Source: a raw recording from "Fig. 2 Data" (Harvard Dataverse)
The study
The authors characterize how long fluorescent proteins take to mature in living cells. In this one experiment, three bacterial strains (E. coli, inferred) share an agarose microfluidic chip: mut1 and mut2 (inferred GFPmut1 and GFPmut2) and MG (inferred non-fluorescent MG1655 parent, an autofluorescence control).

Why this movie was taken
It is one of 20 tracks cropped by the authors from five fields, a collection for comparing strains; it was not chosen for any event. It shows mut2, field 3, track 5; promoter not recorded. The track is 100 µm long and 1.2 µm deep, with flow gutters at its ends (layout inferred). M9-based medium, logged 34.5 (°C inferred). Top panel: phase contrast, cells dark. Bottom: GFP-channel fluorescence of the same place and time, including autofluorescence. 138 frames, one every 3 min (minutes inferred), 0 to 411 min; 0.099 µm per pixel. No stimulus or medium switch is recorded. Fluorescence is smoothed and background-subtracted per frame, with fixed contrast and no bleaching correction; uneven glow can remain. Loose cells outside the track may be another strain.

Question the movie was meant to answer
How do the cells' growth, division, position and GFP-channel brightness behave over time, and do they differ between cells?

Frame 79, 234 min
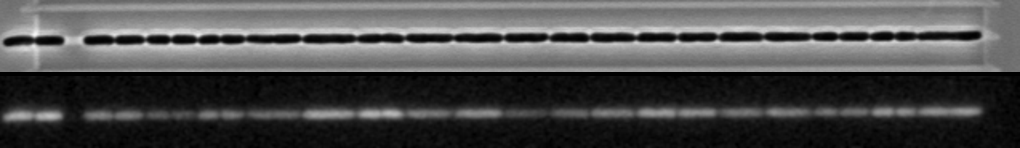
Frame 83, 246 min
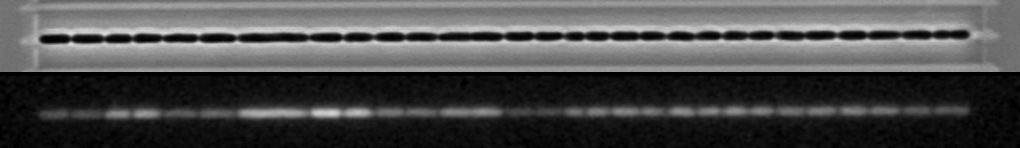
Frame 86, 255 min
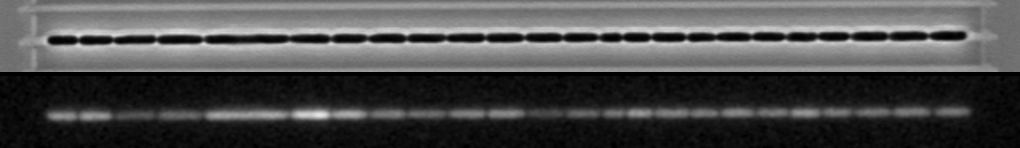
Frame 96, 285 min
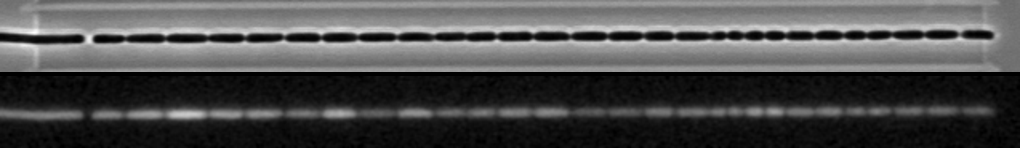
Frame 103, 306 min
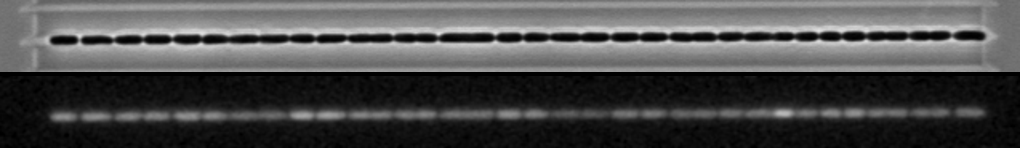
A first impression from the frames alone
A dim GFP state seems to last about five generations, far longer than the file's usual expression memory. Seen: a clearly dim cell or pair recurs in a continuous position just outward of mid-file at 222-234, 246, 258, 270, 291, 303, 327, 339, 360, 375 and 387 min. It is almost stationary at first and then drifts outward with its neighbours, so it follows cells rather than a fixed place in the field. Notes record repeated equally dim daughters at normal growth (246, 306, 372 min), and one branch that rose to middling by 360 min. From about 327 min a bright lineage touches it and the bright-dim boundary survives divisions on both sides. Earlier measurement gave a brightness correlation of only about 0.2 after two doublings, so this lineage is an outlier. Inference: a heritable low state, such as reduced reporter copy number if it is plasmid-borne, a persistent regulatory state or a reporter mutation, rather than ordinary bursts. The middling branch argues against an irreversible mutation in the common ancestor.

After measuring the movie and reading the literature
Long dim bacterial lineage mostly fits expression noise
One line of descent stays about half as bright as its neighbours for five divisions, but after all five the sister branch returns to near-normal brightness, so the dimness is not fixed in the family and is about what slowly fading random differences in protein level can produce.

The first reader saw a dim streak and took it for one lineage. That is right. In a single-file track cells cannot change places, so segmenting septa and aligning cells between frames gives a usable pedigree. From frame 75 to 130 the streak is one line of descent with five divisions at normal intervals, averaging 0.54 of the median GFP after subtracting the level of the non-fluorescent strain. Its cells remain over four times brighter than that strain, so the reporter is working.

The inherited-state interpretation is not supported. A state passed to offspring should mark both daughters' branches. After 5 of 5 divisions the sister branch returned to 0.89-1.08 of the median by 10 frames, with all eight sister-branch cells at 0.81 or above. Choosing the dimmest path partly guarantees brighter sisters, so I simulated that choice: random fluctuation gives sisters averaging 0.91 (0.72-1.15), and the observed mean of about 1.0 fits. The ancestor also dipped at frames 55-64 and nearly recovered before falling again.

Is the path too long for chance? In this movie memory decays with a 44 min time constant, near the 47 min expected from dilution by growth. Simulating it on the real tree gives a median longest low run of 36 frames and a 95th percentile of 57. The observed 59 frames is borderline at the loosest threshold (P = 0.04-0.07), while the movie's longest runs at two stricter thresholds are ordinary (P = 0.20-0.41). The event was picked by eye.

Evidence against this reading must be stated. Across five GFP movies the longest low runs jointly exceed the null (P = 0.002, 0.016 and 0.093 at three thresholds), falling to 0.038, 0.095 and 0.62 without FOV003-003_mut2. Bright runs exceed it too (P = 0.02-0.04). Memory in the other movies is longer than dilution (52-86 v 43-51 min). One-timescale noise is therefore only an approximation, and slower fluctuations, including copy-number drift, are possible. Three of four other GFP movies hold low runs at least as long, two being longer movies.

Over 943 related sister pairs the old-pole daughter is about 4% dimmer, a known direction (PMC11578582). The chain took the old pole at its last four divisions, but the effect is not significant in this movie and barely alters the simulation.

Shown: the lineage, its brightness, and its sisters' return. Untested: the cause, since promoter and copy number are unrecorded. Persistent sub-trees in linear E. coli colonies are already published (PMC10359894). The source paper could not be opened.

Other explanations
1. Heritable low state (regulatory, or low plasmid copy), about 12%. For: five low divisions, and jointly long low runs across movies. In other movies low newborn cells keep 0.56-0.71 of their deficit after 33 min, but high cells keep a similar 0.61-0.75. Against: 5 of 5 sister branches return; the brightness histogram has one peak. Transient copy-number drift cannot be separated from other slow noise.
2. Reporter mutation or loss, under 1%. Against: dim cells are well above MG, and their direct sisters return to normal.
3. Old-pole inheritance as main cause, about 5%. For: the chain took the old pole at the last four of five divisions; over 943 GFP sister pairs old-pole daughters are 4.1 +/- 0.8% dimmer (pairs treated as independent although related). Against: not significant in this movie (-0.012, P=0.61, n=111), nor alone in other2 or other4 (P=0.27, 0.078); too small; adding such a term to the simulation barely changes P (0.056 v 0.037). MG shows -0.011 +/- 0.014 (n=164), which neither shows nor excludes a smaller non-GFP effect.
4. Optical or processing artefact, under 2%. Per-frame background subtraction, smoothing and the row-averaged profile cannot make a dim patch that follows cells and ends at septa. Smoothing does leak light between neighbours.
5. Tracking error, under 3%. Against: single-file order, low skip rate, visual overlay; the pedigree was not hand-checked elsewhere.

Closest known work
- PMC10359894 (opened), Guet et al. 2023: E. coli in linear colonies, with low and high sub-trees of mar-promoter activity persisting over several generations. Same: multigeneration low/high patches on a pedigree. Differs: inducible plasmid promoter, shuffled-tree null, read as promoter-state memory. Left as new here: only one more example, in an unrecorded-promoter GFPmut2 strain, compared with a memory-matched null.
- PMC11578582 (opened by passages), eLife 2024: old daughters have fewer expressed gene products, citing Shi et al. 2020 for native GFP. Same direction as the 4% deficit here. Differs: daughter pairs, not long dim lineages.
- PMC5369309 (opened by passages): mother-machine data; says constitutive expression can oscillate transiently over multiple cell cycles. Differs: mother cells only.
- PMC6137065 and PMC6792439 (abstracts only): old/new-pole growth asymmetry.

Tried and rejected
- Reporter loss: rejected by comparison with MG and by sister return.
- Uneven illumination: rejected by the x profile.
- Clade-wide inheritance: rejected by sister branches, now with a selection-aware simulation.
- Low state stickier than high state: not seen in this movie.
- Inner v outer daughter as source of pole asymmetry: -0.008 +/- 0.008.
- Slow growth of dim cells: division intervals normal; growth rate itself not measured.
- Old-pole inheritance as sole cause: too small.
- Withdrawn after checking: that dilution alone sets the memory in general (true of this movie only), and that the run-length null fits everywhere (it understates extremes across movies).
- Could not be run: promoter or copy-number test; the other 14 movies.

